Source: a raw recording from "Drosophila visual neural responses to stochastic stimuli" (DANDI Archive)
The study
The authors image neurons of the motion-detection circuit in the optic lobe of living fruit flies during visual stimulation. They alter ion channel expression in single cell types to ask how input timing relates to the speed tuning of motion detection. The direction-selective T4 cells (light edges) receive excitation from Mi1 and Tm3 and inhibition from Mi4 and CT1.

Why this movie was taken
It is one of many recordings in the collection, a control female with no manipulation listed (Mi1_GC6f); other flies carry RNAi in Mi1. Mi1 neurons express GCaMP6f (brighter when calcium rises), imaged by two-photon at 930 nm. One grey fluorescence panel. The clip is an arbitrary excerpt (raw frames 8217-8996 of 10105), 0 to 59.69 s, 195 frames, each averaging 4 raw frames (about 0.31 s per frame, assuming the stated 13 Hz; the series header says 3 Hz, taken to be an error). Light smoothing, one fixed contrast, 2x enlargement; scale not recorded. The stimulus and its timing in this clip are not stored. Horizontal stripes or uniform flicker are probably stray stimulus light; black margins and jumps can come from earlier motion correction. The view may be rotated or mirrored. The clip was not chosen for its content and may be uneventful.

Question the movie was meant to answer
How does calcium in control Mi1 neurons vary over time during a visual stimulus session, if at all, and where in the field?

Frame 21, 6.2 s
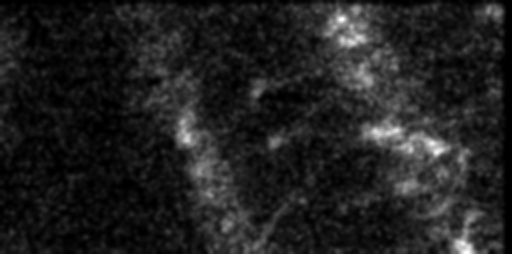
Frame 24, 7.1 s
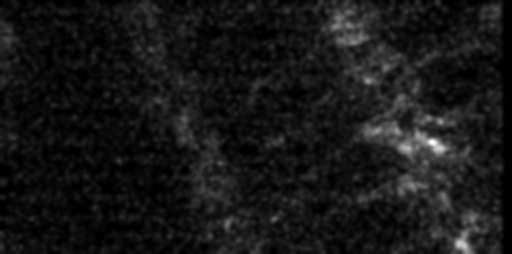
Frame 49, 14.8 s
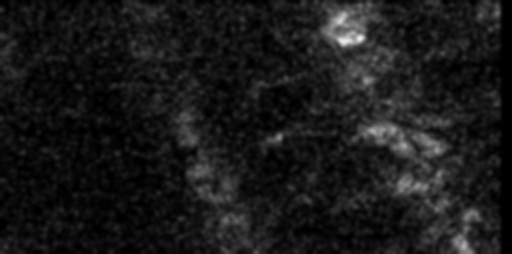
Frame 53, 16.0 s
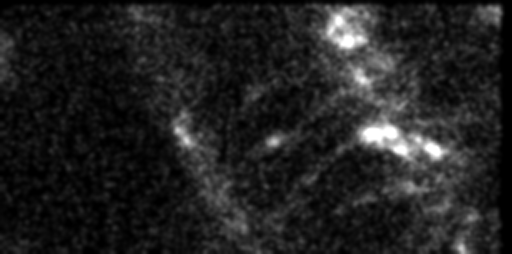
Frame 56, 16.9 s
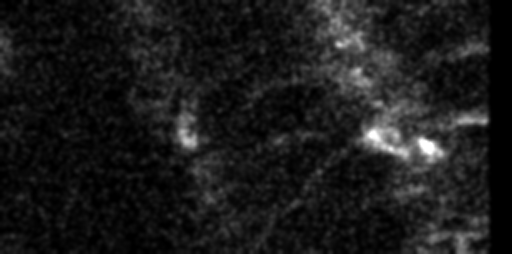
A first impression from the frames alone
Mi1 signal jumps recur with almost clock-like spacing of about 32-33 displayed frames. Seen in frames: abrupt rises fall at frames 21, 53, 86, 118 and 183 (6.2, 16.0, 26.2, 36.0, 56.0 s). The weak rise near frame 151 (46.2 s) fills the gap, so successive intervals are about 32, 33, 32, 33 and 32 frames. Dim phases often fall near mid-cycle (about 1.5, 11.7, 20.3, 31.7, 41.2, 50.8 s). Inference: jitter of about one frame is tighter than expected from spontaneous activity or restless brain movement, so a repeated stimulus epoch of about 130 raw frames is likely. The events were picked by eye, and stimulus-locked movement remains possible. If the header's 3 Hz were correct, the period in seconds would be longer but still regular in frames.

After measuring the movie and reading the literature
Fly visual neurons flash with a 10-second cycle
In one fly, all six regular brightenings of visual neurons, about ten seconds apart, begin within one frame of stripes appearing in the tissue-free part of the picture, so the clock is almost certainly the experimenter's light stimulus, although some of the brightening could come from brain movement at the same moments.

What is missing comes first. No stimulus file, darkness control, red marker or depth measurement exists here, and the brightening at stripe onset is absent in both other recordings that carry the same stripe alternation. The claim therefore concerns one control fly.

Mi1 neurons are the light-increment input to T4 motion detectors, so brightening when the light changes is expected. The first reader saw sharp brightenings at nearly equal intervals and suspected a repeated stimulus.

The rhythm is real. Four regions repeat every 32-33 displayed frames, beyond autoregressive surrogates (P <= 0.002). Six of six expected rises are present: four exceed every rise elsewhere in the clip, whereas those at 150 and 183 are within the upper range of ordinary rises. At the stated 13 Hz the period is 10.0 s.

The picture holds its own marker. Faint horizontal stripes in the tissue-free margin are on for about 16 frames and off for about 16. Fitted without the calcium, they begin at frames 20, 53, 85, 118, 150 and 183, within one frame of six of six events. Among 33 phases of that comb the true one gives the largest composite jump. Tiles not picked by hand agree: 30-68 of 80 rise at each onset, against a typical 13.5. That the stripes are stray stimulus light is inferred.

Processing is an unlikely source. Averaging four raw frames, smoothing and two-fold enlargement have no 32-frame period, and no frame is duplicated. A beat between screen and scanner could make stripes, but it should vary smoothly, while the stripes step on and off, and it would not move calcium. Excerpting limits the evidence to six cycles. Earlier motion correction could alter brightness, but its shifts are not periodic.

Movement is the serious rival. The brain shifts sideways at three of six onsets, and displacement explains 38% of the composite's variance. With it regressed out, all six onsets still rise, though the true phase falls to second of 33 and the top patch to third. Likeness to the usual plane does not fall consistently. I put calcium as the main cause at about 75%, and a stimulus-locked rhythm at 95%.

Patches differ: two are lower and two higher in the stripe epoch, six of six cycles each, but they were chosen after seeing maps and may reflect depth.

The source paper could not be read. The nearest opened paper, PMC13211874, reports Mi1 transients at light onset under a 10 s flash cycle. The rhythm adds nothing new: it is ordinary stimulus locking.

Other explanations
(1) Stimulus-locked movement or depth shift, about 22% as main cause. For: x displacement jumps at 3 of 6 onsets (z 3.0-3.5 at 53, 85, 118) and its mean onset jump ranks 2 of 33 phases; displacement terms explain 38% of composite variance, and regressing them weakens jumps at 53, 85 and 118 and drops the composite from rank 1 to 2 and the top patch to rank 3; sharpness dips at the events. Against: at 20, 150 and 183 x displacement hardly changes (0.4-0.9) and calcium still rises; likeness to the median plane at onset (0.89-0.95) matches pre-event frames (0.89-0.93) and the mean 0.90; lower-M5 does not jump. Depth is unmeasured. (2) Stray light itself brightening the tissue, about 1%: background mean is not periodic (P 0.62), lower-M5 jump z is 0.07. (3) Internal rhythm coincidentally in phase with tissue-free stripes, about 2%. (4) Stripes made by bright tissue, about 2%: stripe power correlates 0.26 with the midway cluster and outlasts it. (5) Events picked by eye: rejected by surrogates and stripe-defined onsets. (6) Processing: addressed in the full report.

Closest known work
Nearest opened paper: PMC13211874 (opened at passages). Same: GCaMP6f in Mi1 rises transiently at light onset, then falls to a plateau; stimulus of 5 s ON and 5 s OFF, 10 s per cycle. Differs: known full-field flashes, averaged responses; here the stimulus is inferred, the jump is patchy, and some patches are lower during the stripe epoch. Left as new: nothing about the rhythm; only the unreplicated patch differences in 1 fly. Also opened at passages: PMC11450186, 5 s full-field flashes, in passages not showing Mi1 responses; PMC7515906, stimulus light within the detector range makes an image artefact, not used there as a clock. Not opened: PMC6079023 (abstract only), Mi1 calcium under optogenetic L1 drive.

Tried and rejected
Margin width, registration shifts and mean background as the clock: not periodic. Simple stripe SD (period 32.75) replaced by cross-half covariance against pixel noise. Individual frames at gain 4 show rows at 57, 65, 87, 89, 91 and 98 and only broad uneven shading at 45, 48, 75 and 78; this is weak by eye. Period peaks in unstriped movies reflect slow drift and harmonics and are not counted. Counts against uniform response: 7 of 80 bright tiles have onset jumps of 0.5 SD or less, and only 32 rank first, 58 rank first or second of 33 phases. Whole-area brightness ranks 2, not 1. Literature searches for the source stimulus found nothing usable.

